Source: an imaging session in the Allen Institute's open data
# The first half-minute of a run: PV interneurons in four visual areas of a mouse that rarely stopped

This mouse ran for 84% of a 63-minute session, at a median of 43 cm/s, and covered about 1.3 km. It took only ten proper rests. Each time it set off again, inhibitory neurons across its visual cortex surged, then settled over the next half-minute while the animal was still gathering speed.

Such long runs separate two things that short bouts mix together: starting to run and being in a run. Starting recruited parvalbumin (PV) interneurons in all four areas recorded. Sustained running kept them well above their resting level in primary visual cortex, but in one higher area especially it raised some PV cells and lowered their neighbours. The moving dots on the screen revealed a second pattern. PV cells gained nothing overall from more dots or more orderly dots, yet in one area their response doubled when a large patch of dots moved differently from its background.

## The cells and the experiment

PV interneurons are mostly fast-spiking basket cells. They collect excitation from many nearby pyramidal neurons and return inhibition to the region of the cell body, where it controls how readily those neurons fire. They are often treated as a gauge of total local activity. Their wiring is more specific than that: a PV cell most strongly inhibits the pyramidal cells that excite it and respond like it (Znamenskiy et al., 2024, Neuron).

The animal was a head-fixed, six-month-old female whose PV cells made the calcium indicator GCaMP6s. A two-photon microscope in the Allen Institute's OpenScope programme recorded four areas at once, each at two depths between 157 and 301 µm, roughly layer 2/3. There were 91 cell bodies: 18 in primary visual cortex (V1), 22 in the lateromedial area (LM), 18 in the anterolateral area (AL) and 33 in the rostrolateral area (RL).

No task was recorded. The mouse saw 1,989 one-second displays of bright dots on a dark screen, half a second apart. Each showed a background moving nominally rightward, leftward or upward, a circular patch moving horizontally, or both in different directions. The displays varied in dot density, speed, patch size and coherence, the fraction of dots moving together. Twelve minutes of flickering spots on a brighter screen ended the session.

Activity is given as a percentage of each cell's usual fluorescence. This is a slow, indirect measure of firing. A little screen light reached the detector. It confirmed the stimulus timing to about 30 ms and is subtracted from the values below.

## PV cells surge when running resumes

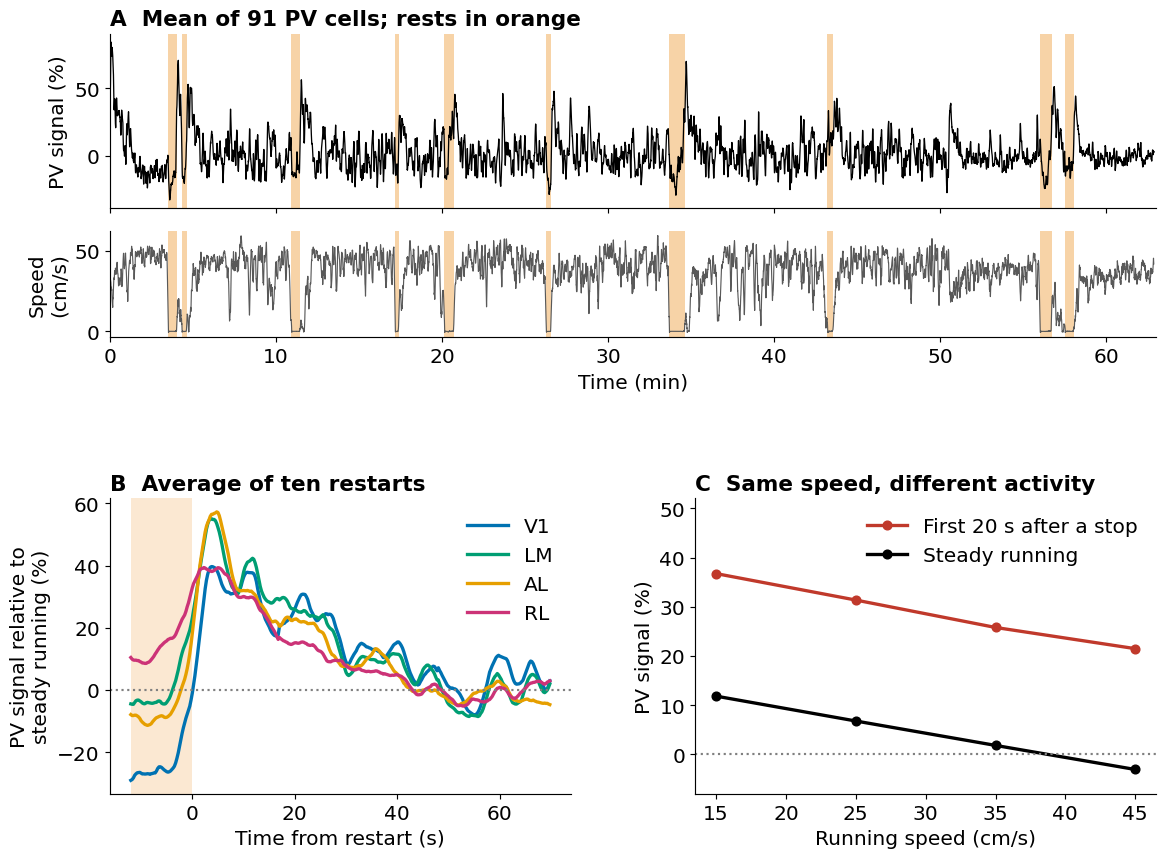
The ten rests lasted 14 to 58 seconds. In the first ten seconds or so after each, PV cells averaged 39% above their level in steady running, meaning more than a minute into a run. The surge appeared at all ten restarts, ranging from 22% to 53%, whereas randomly shifted sets of times never averaged above 13%. It was reliable in 69 of the 91 cells and reversed in only one. Every area took part: 34% in V1, 43% in LM, 45% in AL and 36% in RL.

The rise began before the wheel turned, and RL cells were already 27% above their running level in the last two seconds of rest. The signal peaked about 4.5 seconds after the restart and decayed with a time constant of 17 seconds (95% interval, 14 to 20). That is far slower than the indicator's own decay. Leaving aside the opening of the recording, 91% of the population's most active moments (its top 2%) fell in the seconds around restarts, which made up 6% of the time.

Slow running explains only part of the surge. The mouse restarted haltingly, at 17 cm/s on average, and PV cells were more active at low speeds anyway. But at any matched speed they were about 24 points higher early in a run than later. With speed, unevenness of gait, pupil size and the stimulus all allowed for, 31 of the 39 points remained, and nearly two-thirds survived when speed over the surrounding seconds was included too. The 202 momentary halts within runs left no comparable after-effect. Contamination from surrounding tissue was not the cause either, since subtracting that signal in full left a surge of 35%.

Arousal may contribute. Under the flashing dots, which largely dictated its size, the pupil was no wider during the surge than in steady running. At the two restarts under the steadier light of the spot display, however, its area was 17% and 37% larger.

Rest was not the only trigger. PV cells were also very active as the recording began. They rose by 33% when the bright spot display came on after ten dark seconds and the mouse slowed, although that rise was spread differently across cells and may be partly a response to light. The surge may therefore mark a change of situation, with a restart as the commonest example.

Other work shows that locomotion activates PV cells in V1 (Pakan et al., 2016, eLife). It also shows that noradrenergic axons in cortex are most active at the start of walking and then fade, while cholinergic axons and the pupil stay up (Reimer et al., 2016, Nature Communications). A reasonable guess is that a fading input of the noradrenergic kind drives the surge, directly or through pyramidal cells. Neither transmitter was measured here.

## Rest lowers V1 but splits RL

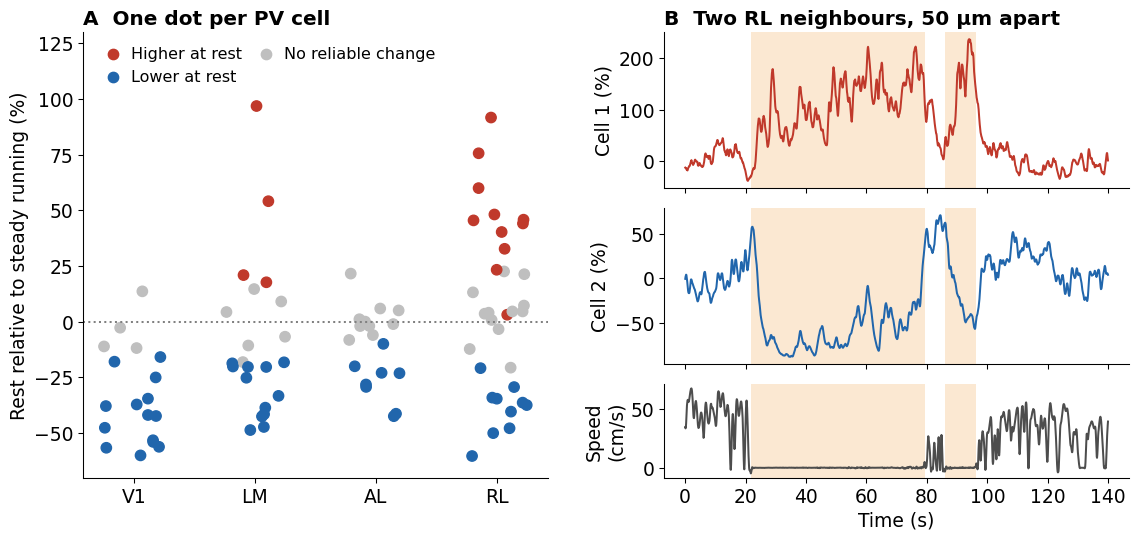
Once the surge had passed, the areas parted ways. In V1, PV cells were 33% lower at rest than in steady running: 14 of 18 fell reliably and none rose. The average fall was only 9% in LM and 11% in AL. RL as a whole barely changed, at 5% higher.

That flat average concealed opposite behaviours. Eleven RL cells were more active at rest and ten were less active, with the other twelve in between. Four cells in the deeper part of LM also preferred rest. The two kinds were intermingled, lying as close as 40 µm, and the figure shows one of the most striking pairs, with stops shaded. Each cell kept its habit: rest effects measured on alternate rests correlated at 0.98 across cells, and at 0.81 between the dot and spot displays.

The RL groups also held together loosely while the mouse ran steadily. Trial-to-trial fluctuations correlated at 0.20 among rest-preferring cells and 0.29 among run-preferring cells, but only 0.12 between the two. The split took several seconds to develop after a stop, and momentary halts did not reproduce it, which argues against the cells merely shifting in and out of focus.

Rest was not always stillness. RL cells stood at 19% above the running level when the wheel trembled most, perhaps from grooming or fidgeting, and at 3% below when it was quietest. The other areas rose with trembling too. Even in the quietest periods, however, the 15 rest-preferring cells averaged 44% above their running level.

In V1, vision and running each held activity up. During four ten-second spells of dark screen, V1 cells fell by 32% to 44% although the mouse kept running. Yet on nearly dark trials they were still 26 points higher in running than at rest, compared with 35 points when dots filled the screen.

PV cells with opposite responses to running are known in V1, where on a grey screen shallow cells lean towards rest and deeper ones towards running (Dipoppa et al., 2018, Neuron). Here even shallow V1 cells preferred running, and in RL both signs occurred at both depths. RL carries a map of the whiskers as well as of visual space (Matsumoto et al., 2025, Frontiers in Neural Circuits). One guess is that its rest-preferring and run-preferring PV cells belong to pyramidal networks fed by different body signals.

## A movement-linked fluctuation crosses area borders

During steady running, PV cells fluctuated together beyond what the stimulus dictated. Pairs correlated at 0.22 within an area and 0.125 between areas, against zero for shuffled trials. Cells about 100 µm apart in depth were nearly as coupled as cells at the same depth (0.20 and 0.245). V1 shared much more with LM (0.19) than with AL (0.06) or RL (0.08). A single common fluctuation accounted for 22% of the variability.

Most cells followed that fluctuation to some degree. They formed a smooth range from weak to strong followers, with no distinct class, but each kept its place through the session. The 26 strongest lay mainly in the higher areas: 11 in RL, eight in LM, six in AL and just one in V1. Identified in the first half of the trials, they correlated at 0.40 across area borders in the second half. This was twice the coupling of the remaining cells to others in their own area (0.19).

These cells became more active whenever the mouse slowed, with a median correlation with speed of −0.44. They also had the largest restart surges, 67% against 28% for the others, yet on average they were no more active at rest than in steady running. They were thus most active during slow or hesitant locomotion. Accounting for running, pupil and eye position reduced their coupling across areas from 0.40 to 0.16. They probably share a movement-related input, and there is no need to suppose that they connect to each other. Brain movement or blood flow that varies with gait could contribute to this coupling.

## More dots do not recruit more PV activity

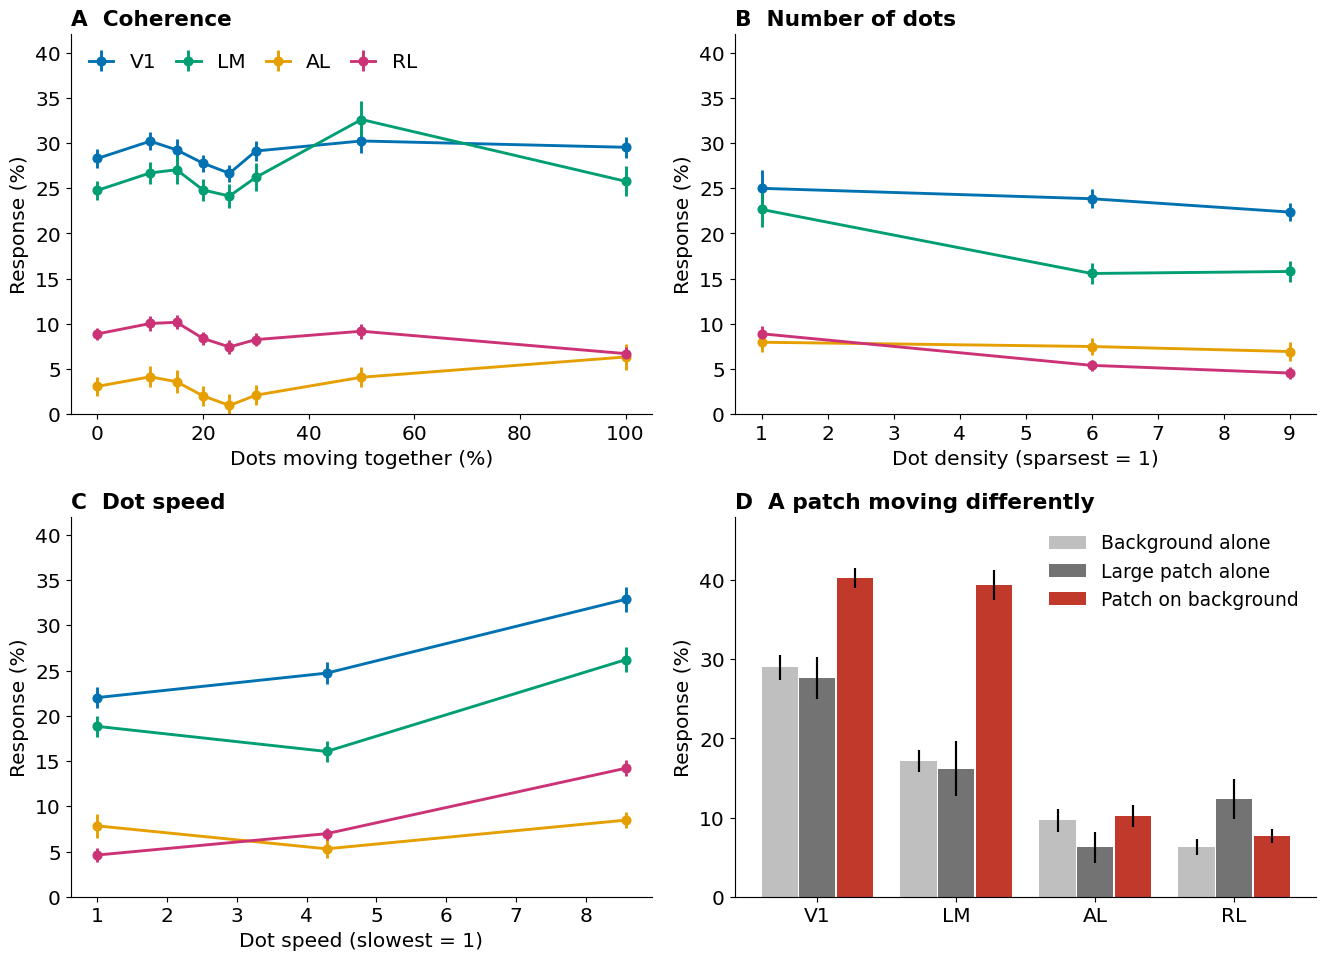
The dot background, which brought light as well as motion, changed the activity of 81 cells. It excited 71 and suppressed ten, relative to trials with only a small patch on an otherwise dark screen. Responses reached half their peak in 0.2 to 0.5 seconds. They averaged 28% in V1 and 23% in LM, but only 5% in AL and 8% in RL. All 18 V1 cells were excited. Only a few cells, in AL and RL, were unaffected by every dot display. They were dim, so weak responses could have been missed.

Making the motion orderly added almost nothing. The population responded by 15.4% to wholly incoherent dots and 15.8% to wholly coherent ones. Individual cells did care, mostly about the final step to full coherence: 24 rose and 22 fell, and the changes cancelled. LM responded best to a half-coherent mixture, at 33% against about 25% at either extreme. AL showed a small increase with coherence, from 3% to 6%, and RL a small decrease. The AL trend fits reports that sensitivity to coherent motion differs among mouse visual areas (Sit and Goard, 2020, Nature Communications), but it is weak evidence.

Nine times as many dots actually lowered the population response, from 15% to 11%. Thirty cells declined and ten increased, with the clearest declines in LM and RL. But the densest dots also made the screen about seven times brighter and narrowed the pupil. The decline emerged only after the first half-second, and it vanished once pupil size was allowed for, leaving no clear change either way.

Only the fastest dots were more effective. A fourfold increase in speed did little, but a nearly ninefold increase raised the response from 12% to 20%, and tripled it in RL. This effect survived allowance for running and eye position.

These results would fit a circuit that normalises its activity. If PV cells sum many pyramidal cells with different preferences, coherent motion should redistribute their input without enlarging it. The extra dots, though, may never arrive as extra excitation, because the pupil and retina adjust to the added light. Both explanations are inferences, because pyramidal cells were not recorded.

## Conflicting motion doubles the response in LM

One change did strongly increase PV activity. In LM, the background alone gave a response of 17%, and the largest patch alone gave 16%. When that patch moved across or against the background, the response reached 39%, close to the sum of the two (panel D above). Seventeen of the 22 LM cells responded reliably more than to the background alone. V1 showed a smaller gain, from 29% to 40%. AL and RL changed little on average.

The patch replaced the background dots beneath it, and the screen gave off the same amount of light with or without it. Nor would extra dots have helped, given the density result. Running and eye position left the gain unchanged. What the patch added was a second direction of motion and a border.

Size mattered greatly. Small patches on the background altered only three of the 91 cells. Shown alone, the largest patch affected 61 cells and the next largest only 11. Most receptive fields may therefore have lain away from the patch centre, near the edge of the largest patch.

One guess is that two directions recruit two sets of pyramidal cells, both feeding the same PV cells. Another is that uniform motion suppresses pyramidal cells through their receptive-field surrounds, and a change of direction releases them, although removing the background altogether gave LM no such release. This session cannot distinguish these accounts from a response to dots appearing and vanishing at the border. LM's lead over V1 could also reflect where its receptive fields happened to fall.

## Ten cells report the animal's state, but direction takes dozens

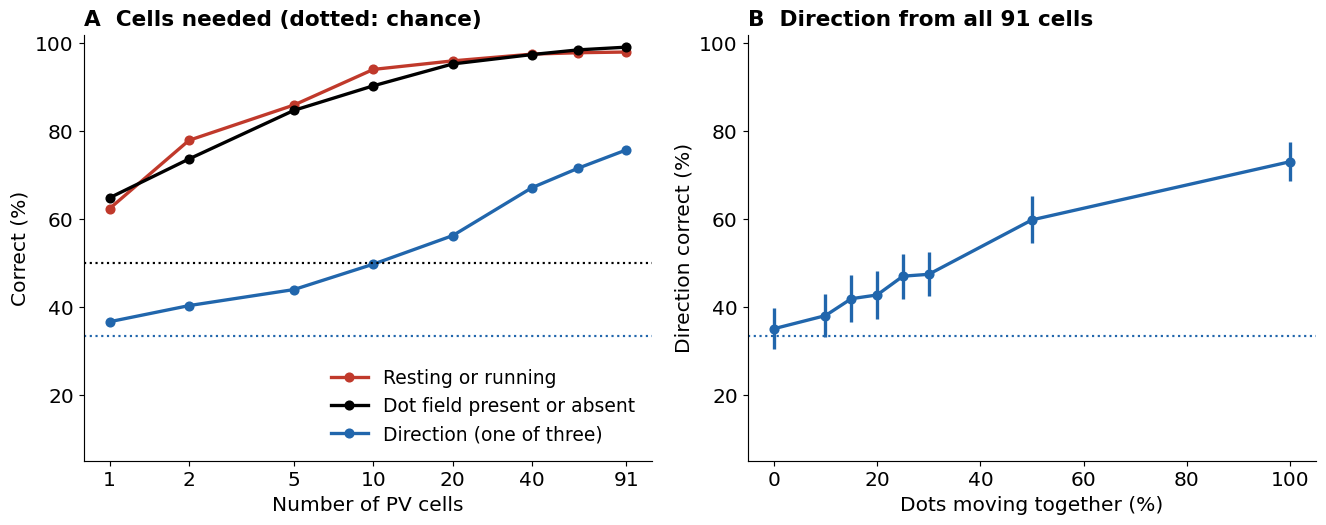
Ten randomly chosen PV cells were enough to tell rest from running with 94% accuracy, from one second of activity in held-out stretches of the session. The average of all 91 cells managed only 62%, so the state lay in which cells were active. Ten cells also told the dot background from a nearly dark screen with 90% accuracy. Chance is 50% for both.

Direction was spread more thinly. Fifty-four cells distinguished the three background directions, but broadly. Among tuned cells that the dots excited, the worst direction typically gave 61% of the response to the best. Rightward motion was preferred by 32 of the 54, including 16 of 20 in RL, the only area where this bias survived allowance for the animal's behaviour. Against a chance level of 33%, ten cells identified direction on 50% of trials, 40 cells on 67%, and all 91 on 76%. LM was the most informative area, reaching 65% with 18 cells, compared with 51% to 55% elsewhere. Accuracy fell to 60% at half coherence and 47% at quarter coherence, and was at chance for incoherent dots.

The mouse itself reacted to direction. Leftward motion sped it up by 8.5 cm/s, while the other directions changed its speed by less than 2 cm/s, and upward motion shifted its eye vertically. Running and eye position alone revealed direction on 60% of trials. With their linear contribution removed, the PV cells still gave 71%, so most of their information appears to be visual. Accuracy did drop to 49% on the 54 trials that fell during rests, when responses in V1 and LM were weaker. Broad but real tuning is what would be expected if each PV cell draws on many pyramidal cells with a bias towards one preference.

## How far this reaches

These results come from one unusually active mouse, ten rests and a small piece of each area. Differences between areas may partly reflect which part of visual space each piece represented, and receptive fields could not be mapped. Calcium in a PV cell body also does not measure the inhibition that its targets receive.

Within those limits, PV cells combined a short-lived signal shared by all four areas with lasting signals that differed between areas and between neighbours. In RL, a comparison of rest with the first seconds of a run would show PV activity rising by about 30 points. The same comparison made a minute later would show almost no average change.

